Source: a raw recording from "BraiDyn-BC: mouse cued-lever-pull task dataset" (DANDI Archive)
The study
25 water-restricted, head-fixed mice were imaged over 15 sessions while learning to pull a lever with the right forelimb within 1 s of a tone and hold it for a water drop. The collection also has resting and sensory-stimulation recordings.

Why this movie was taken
It is one of many task sessions, training day 7, not chosen for what it shows. Female VGluT1-Cre::Ai162 mouse, 142 days old, awake; GCaMP6s in excitatory neurons reports population calcium, not single cells. Dorsal cortex through intact skull: olfactory bulbs top, visual cortex bottom, left hemisphere left. Left panel: blue-excited fluorescence, fixed contrast. Right panel: blue minus violet dF/F (reduces blood-flow signals; some remain on vessels), against each pixel's 25th percentile in this clip, -5.2% (black) to +30.2% (white). Clip 0 to 59.4 s, 199 frames, each averaging 9 raw frames (about 0.3 s); scale not recorded. Tones (0.2 s): 3.8 and 39.1 s (successful pulls; water 4.3, 39.7 s), 31.9 s (missed), 49.1 s (pull too short). Longest pulling 4.0-9.9 s; main licking 4.0-11.5, 13.2-14.1, 39.3-41.4 s; other pulls are scattered. Load-sensor movement is highest at 4-12 and 40-42 s.

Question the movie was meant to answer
How does cortex-wide activity relate in place and time to tones, pulls, licking, water and body movement?

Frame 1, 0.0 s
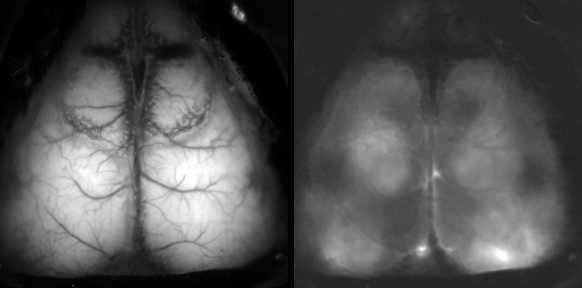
The dorsal cortex here is a sheet of interconnected areas: frontal motor cortex behind the olfactory bulbs, limb and whisker somatosensory cortex in the middle, retrosplenial cortex along the posterior midline and visual cortex at the back. When VGluT1 excitatory neurons fire, calcium enters and GCaMP6s brightens. Each pixel pools many cell bodies and their processes, and the indicator decays over roughly a second, so brief volleys appear smoothed. In this task, sound must be turned into a right forelimb pull. Crossed motor and sensory pathways predict a left-hemisphere forelimb bias, whereas licking, reward and body movement may recruit both hemispheres.

The first tone is still 3.8 s away, yet the cortex is not quiet, because the mouse is already acting: the lever and lick sensors record an uncued pull with licking from 0.0 to 0.3 s. Both central oval domains, probably limb somatosensory and adjoining motor cortex, are active, and both visual regions are raised, the right more strongly. The left oval looks stronger, but averaged over its core it leads only narrowly (about 14% against 13%), so this is weak evidence for crossed forelimb control. Retrosplenial and lateral patches are lower. The sharp signals along the midline sinus and its posterior branches follow vessels, so they probably report residual blood-flow changes.

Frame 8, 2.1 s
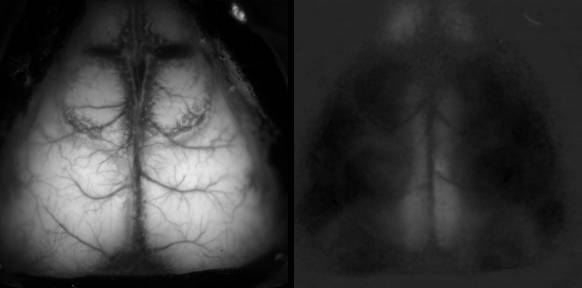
As an uncued pull and its licking end at 0.3 s, excitatory activity passes from lateral sensorimotor and visual areas to the posterior midline. The limb domains hold near 12-14% through 0.6 s and fade by 1.2 s. Visual cortex outlasts them, staying high to 0.9 s before dropping by more than half in 0.3 s. All then fall to or below their clip baseline, fast enough that firing probably stopped and left the indicator to clear. As they fade, both olfactory bulbs brighten, strongest near 1.2 s, perhaps because sniffing drives their VGluT1-expressing mitral and tufted cells; breathing was not reported. Medial frontal cortex rises weakly around 1.5-1.8 s, while retrosplenial cortex climbs in both hemispheres, slightly more on the right, and is still active at 2.1 s.

In other mouse studies, retrosplenial and sensorimotor networks often alternate spontaneously. Here the lateral quieting follows the end of a recorded movement, so loss of motor drive and touch feedback is a sufficient explanation. The sharp midline vessel signal is gone by 0.6 s, right after the last lick contact and before the cortical domains fade, supporting a separate, vascular origin.

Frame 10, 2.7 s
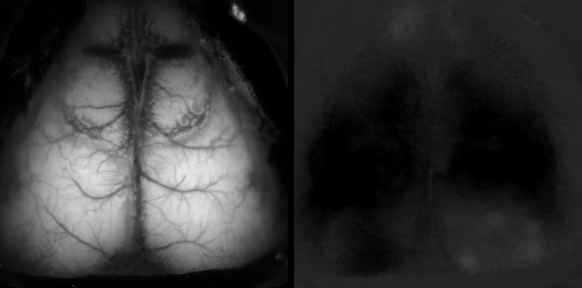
Excitatory activity now drops across most of the dorsal cortex, and the retrosplenial burst ends. Retrosplenial cortex returns to near its clip baseline by 2.4 s while sensorimotor cortex in both hemispheres sinks to the bottom of the displayed range. Because these regions fall together, this step looks less like simple alternation between them and more like a shared withdrawal of drive, perhaps a lull in arousal or movement. The retrosplenial fall within about 0.3 s is fast for GCaMP6s, so firing had probably already stopped, and residual blood-flow correction could add to it.

By 2.7 s the right visual region recovers modestly above baseline, while the left stays weaker, with a low posterior patch. This asymmetry, also present at the start, may reflect spontaneous activity or unequal visual input. The olfactory bulbs continue to fade. With the tone still about 1 s away, sensorimotor cortex shows no forelimb-specific preparation, only quiet.

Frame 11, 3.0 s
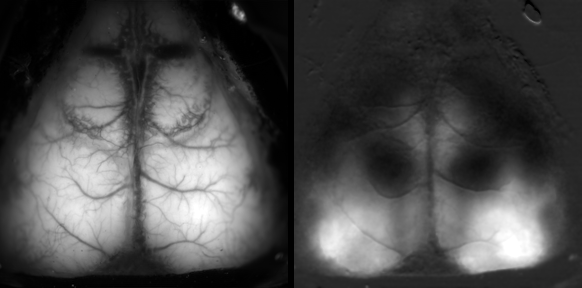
Both visual regions switch from near baseline to strong population firing within about 0.3 s, ending the cortex-wide lull. The right side leads in strength, as its small recovery at 2.7 s hinted, and its posterolateral part reaches the top of the range. The rise also shows in the uncorrected fluorescence, so it is not just a product of blood-flow subtraction. Retrosplenial and medial cortex rise more moderately in both hemispheres, while two oval domains, probably limb somatosensory cortex, stay low, as does much of lateral frontal cortex.

The tone is still 0.8 s away, so sound cannot be the trigger, and the pattern is bilateral and posterior rather than forelimb-motor. Eye opening or movement, a light change or spontaneous arousal are all possible. Relief-like shading along the skull edge suggests the preparation shifted slightly, which fits a small movement accompanying arousal, but too little to explain this broad visual signal.

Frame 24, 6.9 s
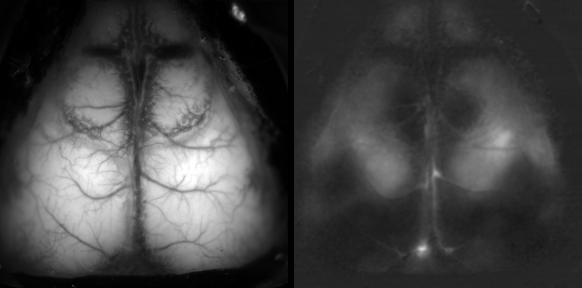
Cue, pull and licking switch the cortex from a posterior visual state to a sensorimotor one. The visual burst has largely subsided by 3.6 s, before the tone. At 3.9-4.2 s, as pulling and licking begin, the olfactory bulbs and frontal and limb cortex become active in both hemispheres, with small posterolateral patches that could include auditory input. By 4.8 s activity narrows to lateral frontal cortex and the two oval domains that were lowest at 3.0 s, supporting their identity as limb somatosensory cortex. Medial frontal, visual and posterolateral cortex, probably including whisker areas, are low.

The ovals stay active through 6.9 s, longer than one indicator decay, so firing probably continues, driven by movement and touch feedback. The left oval leads modestly up to 6.6 s (about 11% against 9%), as right-forelimb use predicts, but by 6.9 s the two are equal and the strongest cortical spot is at the right oval's anterolateral edge, ipsilateral to the pulling limb. Bilateral posture, licking or left-limb movement therefore probably contribute. The midline and posterior vessel signals return as licking begins, dip at 4.8 s and strengthen again, probably residual blood-flow changes.

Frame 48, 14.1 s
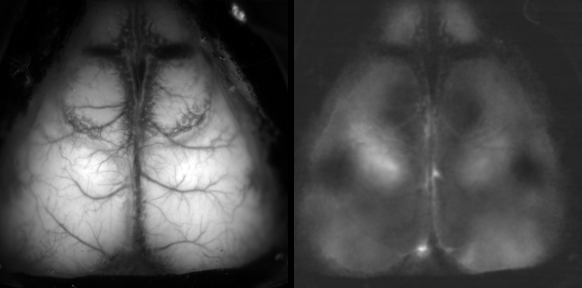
Sustained movement holds limb cortex active, and the network then collapses into another lull. Both limb ovals strengthen to about 18-21% by 9.3 s, while visual and medial frontal cortex stay low. The earlier right anterolateral hotspot fades. The ovals outlast the long pull, which ended at 9.9 s: the left peaks at about 24% near 11.1 s, while licking continues, so pulling alone does not explain them; licking, posture and body movement probably add drive.

From 10.8 s activity spreads into lateral frontal and whisker cortex, with the left limb oval leading, and as licking ends at 11.5 s visual cortex joins weakly, near 12.0 s. The olfactory bulbs also peak then. By 12.9 s most cortex is low, posterior visual areas lowest. Retrosplenial cortex rises first at 13.2 s, with right visual cortex, as a second lick bout begins.

By 14.1 s the left limb oval is strongly active again (18% against 11% on the right), while lateral, probably whisker, patches are low. A pull is recorded at 13.6-14.2 s alongside the licking, so this left bias fits right-forelimb use. The vessel signal falls within 0.3 s of the end of the first lick bout and returns with the first contacts of the second, so it follows licking, probably through blood or pressure changes, more closely than it follows pulling.

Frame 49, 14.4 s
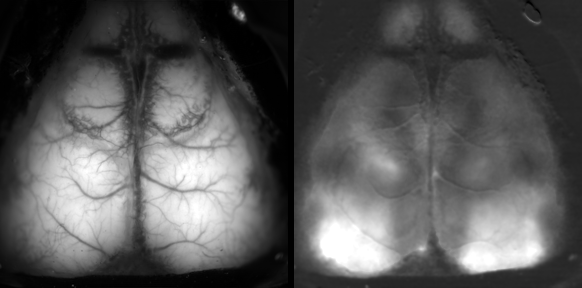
Excitatory neurons in both visual regions fire a strong, nearly synchronous volley within about 0.3 s, repeating the kind of event seen at 3.0 s. Posterolateral visual cortex goes from modest activity to the top of the displayed range on both sides, without the clear right lead of the first burst. More anterior visual areas rise somewhat less, and retrosplenial cortex only doubles, from about 5 to 11%, leaving a distinct border along its lateral edge. The left limb oval stays active near 17%, so visual recruitment does not require the limb-cortex quiet seen at 3.0 s.

No tone is near, and the burst follows the end of the second pull and lick bout (14.1-14.2 s), so cue processing is unlikely. The brain again shifts slightly, in the same direction as at 3.0 s, too little to explain such broad areas but consistent with one small, stereotyped movement accompanying both bursts. A blink, gaze shift or arousal change could link the two; in head-fixed mice saccades drive visual cortex partly through the pulvinar, even on a uniform screen (PMC9534749). Eye data would be needed. The midline and posterior vessel signals weaken as visual cortex rises, so they do not follow its firing.

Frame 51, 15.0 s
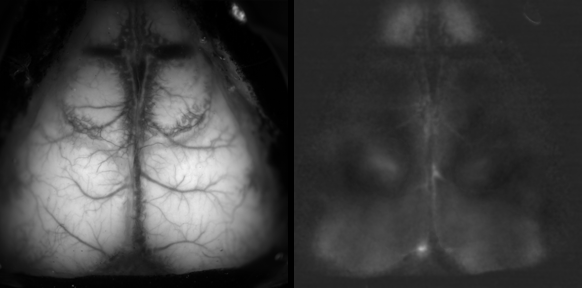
Excitatory firing in visual cortex has stopped or dropped sharply, and the whole dorsal cortex is sinking into another lull. Both visual regions fall from the top of the range to moderate activity by 14.7 s and only slightly above baseline by 15.0 s, fading together, as at 3.0-3.6 s. Frontal and lateral cortex also drop, so a shared loss of drive probably accompanies the end of the visual volley.

This fall is fast for GCaMP6s, so the volley was probably brief, and residual blood-flow correction or motion may have added to its peak. Its boundary with retrosplenial cortex still argues for a largely neuronal source.

The left limb oval stays weakly active inside a quieter surround, with a fainter right counterpart, perhaps from ongoing posture or small limb movements. The olfactory bulbs fade less than visual cortex. The posterior midline vessel spot persists as the surrounding cortex falls, again pointing to a vascular origin.

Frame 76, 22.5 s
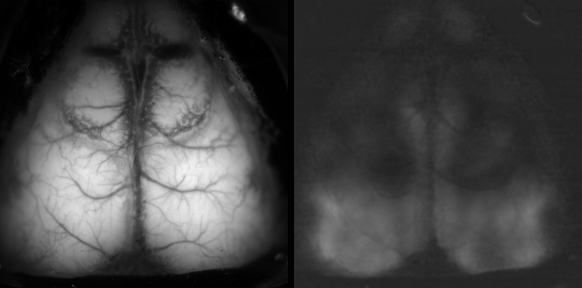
Excitatory activity moves through sensorimotor, midline and visual states without any tone, and the strongest limb firing belongs to an uncued pull. Both limb ovals rise modestly at 16.2 s, around a brief pull at 16.1 s, and fade by 17.4 s. At 17.7 s paired medial frontal and lateral patches fire with both ovals still quiet. This resembles a whisker motor-sensory pair, since whisker sensory cortex densely innervates a frontal area that can initiate whisking (PMC5196025); whiskers were not reported. Activity then passes to a bilateral limb and lateral frontal arc as the mouse pulls (17.9-18.6 s) and licks (18.0-18.5 s). The arc peaks near 18.9 s, stronger on the right, opposite to a simple right-forelimb prediction, so licking, posture or the other limb probably contributes. Limb cortex also brightens in uncorrected fluorescence, supporting a neuronal source.

The vessel signal peaks at 18.3 s with the licks and is gone by 18.9 s while limb cortex still fires. The olfactory bulbs peak at 19.5 s, about a second after the movement ends.

Medial frontal and retrosplenial cortex then rise together along the midline from 20.4 s. Lateral visual patches join at 21.9 s, and at 22.2 s both visual regions fire an abrupt volley, again with a slight shift of the brain; by 22.5 s it has halved. Posterior midline activity also preceded the 3.0 s burst, so this may be a recurring, arousal-linked sequence.

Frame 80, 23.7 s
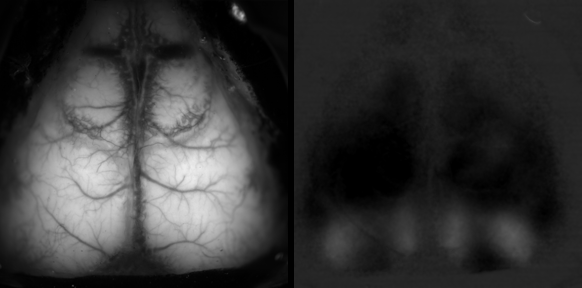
The posterior state breaks down in steps: a second, left-weighted visual volley, a cortex-wide withdrawal of firing, then a patterned posterior restart. After the bilateral volley at 22.2 s had halved, left posterolateral visual cortex fires again at 22.8 s (about 19%), with a narrower lateral strip on the right, while retrosplenial and medial frontal activity is already fading and the olfactory bulbs brighten. A brief pull was recorded at 22.4 s, but limb cortex does not rise with it. This volley favours the left, so no fixed right-sided bias drives these events.

By 23.1 s frontal and limb cortex sink to the bottom of the range, and by 23.4 s visual cortex follows, the right lower than the left. The bulbs fade more slowly.

At 23.7 s four patches re-emerge in mirror-image pairs: lateral visual cortex and a medial pair probably spanning posterior retrosplenial and medial visual areas, with visual cortex between them still low. Such symmetry suggests shared callosal or thalamic drive rather than a local visual stimulus. With no tone near and limb cortex still quiet, this is probably spontaneous, arousal-linked switching.

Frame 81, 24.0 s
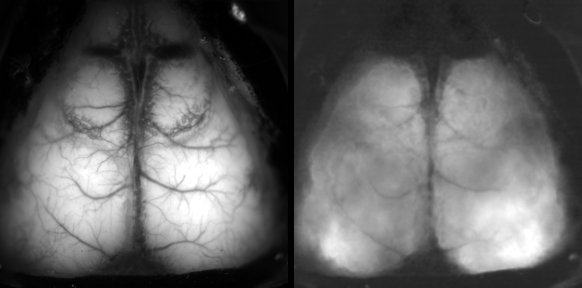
Excitatory neurons across nearly the whole dorsal cortex fire together within about 0.3 s, turning the posterior restart into a cortex-wide activation. The lateral visual patches that led at 23.7 s become its strongest sites. The right one spreads across much of visual cortex, while the left peak stays confined posterolaterally, so symmetrical onset gives way to a right-weighted response. Medial frontal cortex also rises strongly. The limb ovals reach a lower level but climb almost as far, because they start from the bottom of the range; a right lateral frontal patch lags.

Uncorrected fluorescence brightens too, and the olfactory bulbs stay low, which argues against a uniform illumination change. Vessels are darker than the surrounding cortex, unlike the earlier bright vessel signal, so that blood-flow pattern does not explain the rise.

With no tone near and no pull or lick recorded, arousal or a rebound of recurrent and thalamocortical drive after the deep lull is the likeliest cause. Unlike the 3.0 and 14.4 s bursts, this one recruits frontal and limb cortex. In some other GCaMP6 lines, brief cortex-wide events can be epileptiform, recurring with a stereotyped shape (PMC5604087); one frame cannot exclude that.

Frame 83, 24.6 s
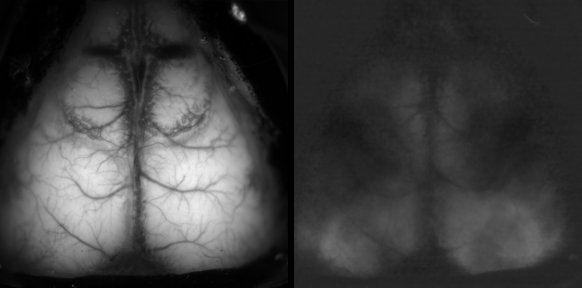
The cortex-wide activation ends within about 0.6 s, leaving the same posterior visual network that led into it. Frontal, limb and retrosplenial cortex fade together but only partly by 24.3 s, then drop steeply by 24.6 s. A single volley followed by GCaMP6s clearance should fall fastest at first, so excitatory firing probably continued to about 24.3 s and then stopped almost everywhere. Uncorrected fluorescence dims too, although the final fall is fast for this indicator and blood-flow subtraction may steepen it.

Lateral sensorimotor cortex falls furthest, to or below its clip baseline, while weak medial strips remain. Visual cortex stays moderately active on both sides, so it either decays from a higher peak or still fires. On the right, a lower core, probably primary visual cortex, now sits inside a more active rim of likely higher visual areas, echoing the quiet zone between patches at 23.7 s. This ordered retreat fits spontaneous network switching, but does not exclude an epileptiform event.

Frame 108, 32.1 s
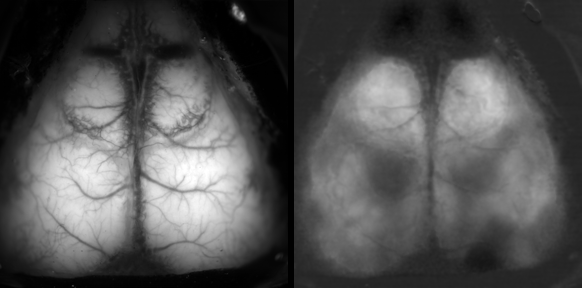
Excitatory networks swing repeatedly between near-silence and broad firing, and the missed tone arrives during this cycling. After a deep lull at 25.8 s, both limb ovals rise to about 7-8% at 26.4-26.7 s, around brief pulls at 25.9 and 26.4 s. Visual cortex then fires a strong bilateral burst at 27.0 s, brighter on the right, with another slight brain shift; weak limb activity near 28.2 s follows a pull at 27.8 s.

After the next lull, visual cortex again leads: its right side fires from 29.1 s and both sides at 29.4 s, and only at 29.7 s do both frontal lobes peak in a broad activation in which the limb ovals rise least. By 30.9 s most of the cortex is low again, except small medial frontal and lateral patches that persist faintly to 31.8 s.

Just after the 31.9 s tone, the frontal and lateral pattern surges at 32.1 s, with a low right posterior visual patch. Its onset fits a sound response, but a very similar map appeared at 29.7 s without a tone, and faint medial frontal and lateral patches were there beforehand, so sound need not have caused it. The limb ovals remain relatively low, consistent with no pull, and the olfactory bulbs are low in both events. The maps differ from the one at 24.0 s, so these are not one stereotyped discharge, although an epileptiform explanation is not excluded.

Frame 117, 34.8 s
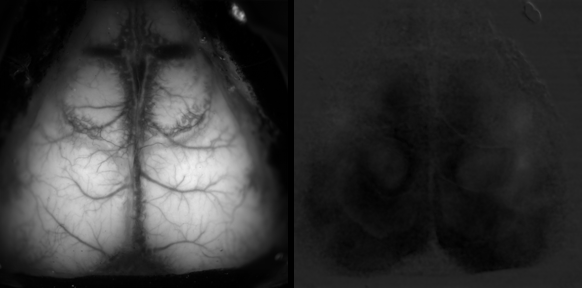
After the missed tone, excitatory firing passes from frontal to visual to limb cortex, then ends in another lull. The frontal activation halves by 32.4 s and is nearly gone by 33.0 s, leaving small paired medial frontal patches and weak posterolateral activity. Visual cortex then fires strongly, peaking near 33.9 s, broad on the left but confined to a lateral strip on the right, much like the 22.8 s burst. The olfactory bulbs rise with it, as they did then, perhaps through renewed sniffing.

A brief pull is recorded at 33.8 s, about 1.9 s after the tone and too late for water. The limb ovals begin to rise as it happens and stand out in both hemispheres at 34.2 s (about 6%) as visual cortex fades, so this handover probably carries movement feedback. The near symmetry and small size suggest a weak or postural action rather than a full pull.

By 34.8 s most cortex is below baseline, with only faint limb and right lateral activity left. Sequential recruitment favours network switching over one uniform discharge, but does not exclude epileptiform activity.

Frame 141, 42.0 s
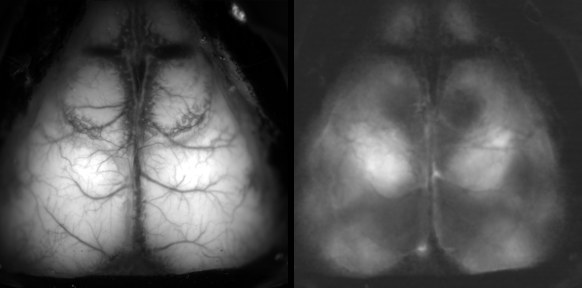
A successful cue-pull-reward trial takes the cortex from spontaneous cycling to sustained limb sensorimotor firing. Before the tone, limb cortex rises to about 8% on the left and 5% on the right at 35.7 s, after a brief pull at 35.2 s. At 37.2 s paired medial frontal and lateral, probably whisker, patches fire while the limb ovals and olfactory bulbs are low; this map closely matches the one at the missed tone, yet no tone is near. Visual cortex then builds from 38.1 s and is high on both sides (16%) by 38.7 s, just before the 39.1 s tone. The missed tone instead met a cortex near baseline. This may reflect readiness, but three trials cannot establish it.

As pulling and licking begin, visual activity drops and the vessel signal returns. By 39.6 s, 0.5 s after the tone, lateral frontal and limb cortex are rising on both sides. Limb cortex strengthens through 40.5 s and again to 42.0 s (about 26% left, 18% right), also in uncorrected fluorescence, while medial frontal cortex stays lower. That last peak follows the final lick contact at 41.4 s, during the period of strongest recorded body movement, so movement and posture feedback probably dominate over cue or water. The left oval leads throughout, as right-limb use predicts, but the right anterolateral hotspot returns too.

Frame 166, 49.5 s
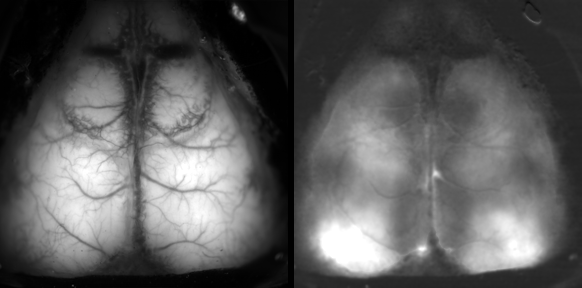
Limb cortex winds down after the rewarded trial, recovers without reward, and the fourth tone then catches visual and limb cortex already active. By 43.2-43.5 s the limb ovals have faded to a third or less of their peak. A weak, left-biased limb state returns, and after a brief pull at 45.2 s the left oval rises to about 14% against 7-10% on the right, as crossed forelimb control predicts. The ovals are active again at 46.8-47.4 s. The vessel signal stays absent throughout; no licks are recorded either, so it does not simply follow limb-cortex firing or lever use, and licking is the better candidate.

Visual cortex peaks at 47.4-47.7 s as the ovals fall, again with a slight brain shift, and is already declining at 48.3 s, when limb cortex is nearly silent. Limb cortex then climbs to about 6-7% by 48.6 s, before the tone.

At 49.5 s, 0.4 s after the tone and just after the short pull at 49.3 s begins, visual cortex reaches the top of the range, strongest on the left, and frontal, limb and retrosplenial cortex have joined in both hemispheres. Sound, arousal and the pull could all contribute, but visual and limb activity predate the cue. The vessel signal returns with the licks at 49.2 s. Visual activity has now preceded every tone that drew a pull, including this failure, so it might favour responding but does not ensure success.

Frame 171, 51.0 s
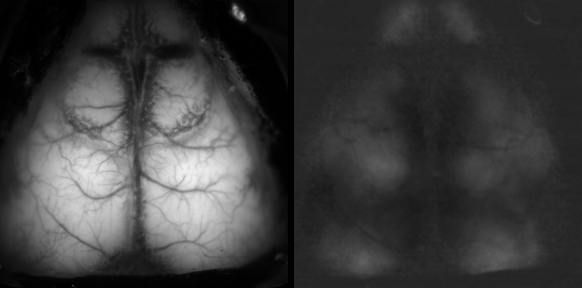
The failed pull leaves only a brief sensorimotor response, and without reward the cortex falls back into a lull. Visual firing fades first, by about a third by 50.1 s, while lateral frontal cortex strengthens slightly, the limb ovals hold, and a right lateral patch, possibly whisker or mouth cortex, appears. Through 50.4 s the limb ovals stay nearly steady, about 19% on the left and 14% on the right, so their neurons probably keep firing. Licking to 49.9 s and a second, equally brief pull at 50.2 s could sustain them. The left lead is what right-forelimb feedback predicts, while medial frontal cortex stays lower, as on successful trials.

From 50.7 s activity drops almost everywhere, and by 51.0 s only weak limb and visual patches remain. Both rewarded trials kept limb cortex active longer, probably because licking and body movement continued. The vessel signal is largely gone by 50.1 s, just after the last lick, and the second pull, made without licking, does not bring it back. The olfactory bulbs rise from 50.4 s and peak near 50.7 s as cortex quiets; earlier peaks at 1.2, 19.5 and 42.6 s also followed movement, so sniffing or a change in breathing after movement is more likely than a specific response to missing water.

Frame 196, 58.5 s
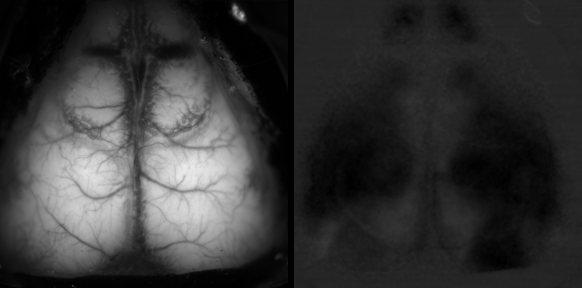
Without another tone, the cortex runs through midline, sensorimotor and visual states, with an uncued pull and lick bout in the middle. A brief pull at 52.1 s is followed by almost no limb activity. Retrosplenial cortex is clearly raised with left-weighted visual cortex by 53.4 s, while limb cortex sits near the bottom of the range. At 54.0 s paired medial frontal and lateral, probably whisker, patches fire with the ovals still quiet, as they did at 17.7 s just before the other uncued pull and lick bout. As the mouse pulls and licks (54.1-54.4 s), both limb ovals rise to about 20% by 54.6-54.9 s, with broader frontal and lateral recruitment. Limb cortex also brightens in uncorrected fluorescence. The response is nearly symmetrical, so right-forelimb feedback alone does not explain it, and strong limb firing needs neither cue nor reward. The vessel signal peaks with the licks and fades while limb cortex still fires.

The ovals decline through 56.1 s, the left lasting longer, and the olfactory bulbs again peak after the movement, at 55.8 s. At 57.6 s, with limb cortex near baseline and no tone or pull, visual cortex fires an abrupt bilateral volley, stronger on the left (29% against 22%), with retrosplenial cortex at half that strength and another slight brain shift. It fades by 58.2-58.5 s into a deep lull, leaving faint retrosplenial and medial visual activity.

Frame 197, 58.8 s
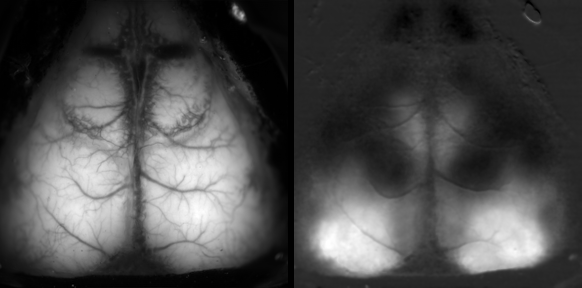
Excitatory neurons in both visual regions break the lull with a strong, nearly symmetrical volley that rises within about 0.3 s. It is the second in 1.2 s, after the left-weighted volley at 57.6 s, and its map almost reproduces the 3.0 s burst. Retrosplenial and medial frontal cortex join more moderately, while the limb ovals, lateral sensorimotor cortex and olfactory bulbs stay low. The posterior visual cortex also brightens in uncorrected fluorescence, and vessels remain darker than the cortex around them, so blood-flow correction is unlikely to explain the burst.

The faint retrosplenial and medial visual activity at 58.5 s was probably what remained of the previous volley rather than the start of this one, since the strongest firing now arises elsewhere. Right posterior visual cortex goes from one of the quietest areas to near the top of the range, suggesting fresh thalamocortical or recurrent drive, perhaps a rebound from the lull.

The last tone was almost 10 s ago and no pull or lick is recorded, so neither is needed. The brain shifts slightly in the same direction as in the earlier visual volleys, which fits a small, repeated movement such as a blink or twitch. Whether it causes, follows or merely accompanies the firing cannot be told here; arousal, gaze or a light change remain possible.

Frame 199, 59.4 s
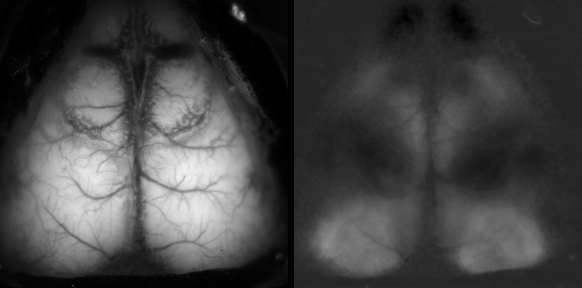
Visual cortex holds its volley for about 0.3 s and then loses much of its drive, while lateral frontal cortex joins late. At 59.1 s both visual regions are still near peak and paired lateral frontal patches have appeared. By 59.4 s visual activity has more than halved on both sides, whereas the frontal patches fade less. This plateau and steep fall suggest that firing stopped after 59.1 s. The skull-edge relief also disappears by 59.4 s, so the end of a small shift may exaggerate the drop.

The limb ovals stay low, especially the right, and the olfactory bulbs remain below their baseline. The frontal recruitment therefore does not resemble the limb-dominated pulling state; it could reflect orofacial movement or spontaneous spread from posterior cortex. The clip ends before any handover to limb cortex can be seen.

Across the clip, limb firing rises and falls with recorded body movement (correlation near 0.75), whereas visual firing does not (about -0.2). Most of the sharpest visual volleys come with a tiny brain shift in the same direction and often without a tone, pull or lick, so a small eye, eyelid or head movement, or the arousal behind it, probably accompanies them.

